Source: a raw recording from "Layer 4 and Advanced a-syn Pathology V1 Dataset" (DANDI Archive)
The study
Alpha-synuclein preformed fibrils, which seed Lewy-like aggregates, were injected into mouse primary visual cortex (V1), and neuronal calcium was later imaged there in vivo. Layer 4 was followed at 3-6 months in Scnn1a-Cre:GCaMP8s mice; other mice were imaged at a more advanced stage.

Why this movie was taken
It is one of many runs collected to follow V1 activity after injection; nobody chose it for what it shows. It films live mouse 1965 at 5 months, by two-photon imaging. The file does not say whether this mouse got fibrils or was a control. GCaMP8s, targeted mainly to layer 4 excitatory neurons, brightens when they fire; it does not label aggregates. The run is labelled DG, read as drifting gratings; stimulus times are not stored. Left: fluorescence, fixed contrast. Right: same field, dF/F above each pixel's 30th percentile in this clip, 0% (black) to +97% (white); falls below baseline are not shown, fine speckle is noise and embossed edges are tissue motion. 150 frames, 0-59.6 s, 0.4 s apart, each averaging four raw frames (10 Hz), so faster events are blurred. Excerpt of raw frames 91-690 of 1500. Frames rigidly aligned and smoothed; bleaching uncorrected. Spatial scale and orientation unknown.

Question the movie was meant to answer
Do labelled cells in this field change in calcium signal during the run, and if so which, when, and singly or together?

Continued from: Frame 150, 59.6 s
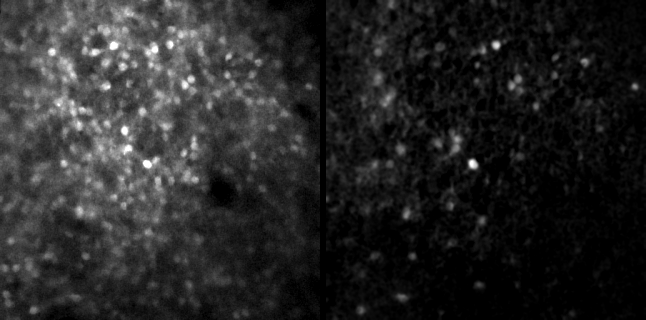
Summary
Layer 4 excitatory neurons of V1 combine thalamic input, recurrent excitation and local inhibition, and GCaMP8s reports their spiking as calcium rises. In this movie, small, overlapping subsets of neurons were active on top of a shared diffuse signal that rose every 4.0 s, from near 1.6 s to 58.4 s, with one extra, off-beat rise at 52.4 s. Individual neurons flared and faded: one beside the vessel-like gap at 11.2 and 14.8 s, one at the cluster's margin at 16.4-20.4 s, and one in the cluster at 59.6 s. Others stayed raised for seconds, including a cluster soma from 26.4 s past 40 s. After gratings end in V1, GCaMP8s signal halves in about 0.14 s [PMC10060165], so such plateaus and slow fades suggest continued, tapering firing. Between rises the population fell nearly quiet, as at 17.6 s. The shared signal is probably neuropil and out-of-focus cells driven by gratings: it is regular, its size follows local label density, and another grating run of this mouse at 5 months shows a weaker 4 s rhythm at nearly the same time within the run clock, while a spontaneous run from another mouse shows none. The same mouse's 3-month grating run shows none either. In layer 2/3, neuropil follows gratings more reliably than somata do [PMC5519560]. Small sideways slips (14.0, 38.4-39.6, 44.0, 54.4 s) do not follow the 4 s rhythm, but arousal or movement in depth is not excluded.

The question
Partly answered. Labelled cells clearly change, both singly and in small overlapping groups. Single-cell events stand out at 16.4-18.4 s and 59.6 s; small groups are active at 8.0, 12.0-12.8, 28.8-32.8 and 52.4-53.6 s. At 12.8 and 32.8 s active somata outlast the shared signal, and between 52.8 and 53.6 s a group is strong while the haze vanishes, so cell signals are not just haze. At 18.4 s the field rises together, but most somata are not individually recruited. The 4 s lock makes visual drive of the shared signal likely, but without stimulus times or running records, individual cells' visual responses cannot be separated from spontaneous or arousal-related activity. Treatment is unknown, so nothing here bears on alpha-synuclein.

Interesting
First, cell onsets gathered on the shared signal's rise, with about twice the chance number at mid-rise (10, 14.4, 18.4, 22.4 s) and no excess before its fall, although many cells began at other phases. This suits stimulus-onset drive, with different cells answering different gratings. Confidence is moderate for the timing and low for the cause. Aligning single-cell traces to stimulus onset and offset across the full run would test it.

Second, the shared signal had a consistent leading side: in all 13 cycles compared, the sparse tissue beyond the gap was ahead on the rise and lower on the fall, leading the opposite part of the cluster by roughly 0.2 s or more, longer than one 0.1 s scan. Retinotopically ordered drive or spread of activity through cortex could do this, but a tilted focus or mixed depths could contribute. Confidence is moderate for the lag and low for the cause. Faster imaging with retinotopic mapping and a calcium-insensitive reference would separate them.

Third, nearby neurons traded activity (19.2-20.4 s, and on the sparser flank at 46.8-50.8 s). This fits the diverse, only weakly clustered tuning known in mouse V1 [PMC4974656], or local inhibition. Confidence is moderate that cells differ, but low on mechanism. Neuropil-corrected tuning curves over repeated trials would test tuning; targeted single-cell stimulation would test inhibition.

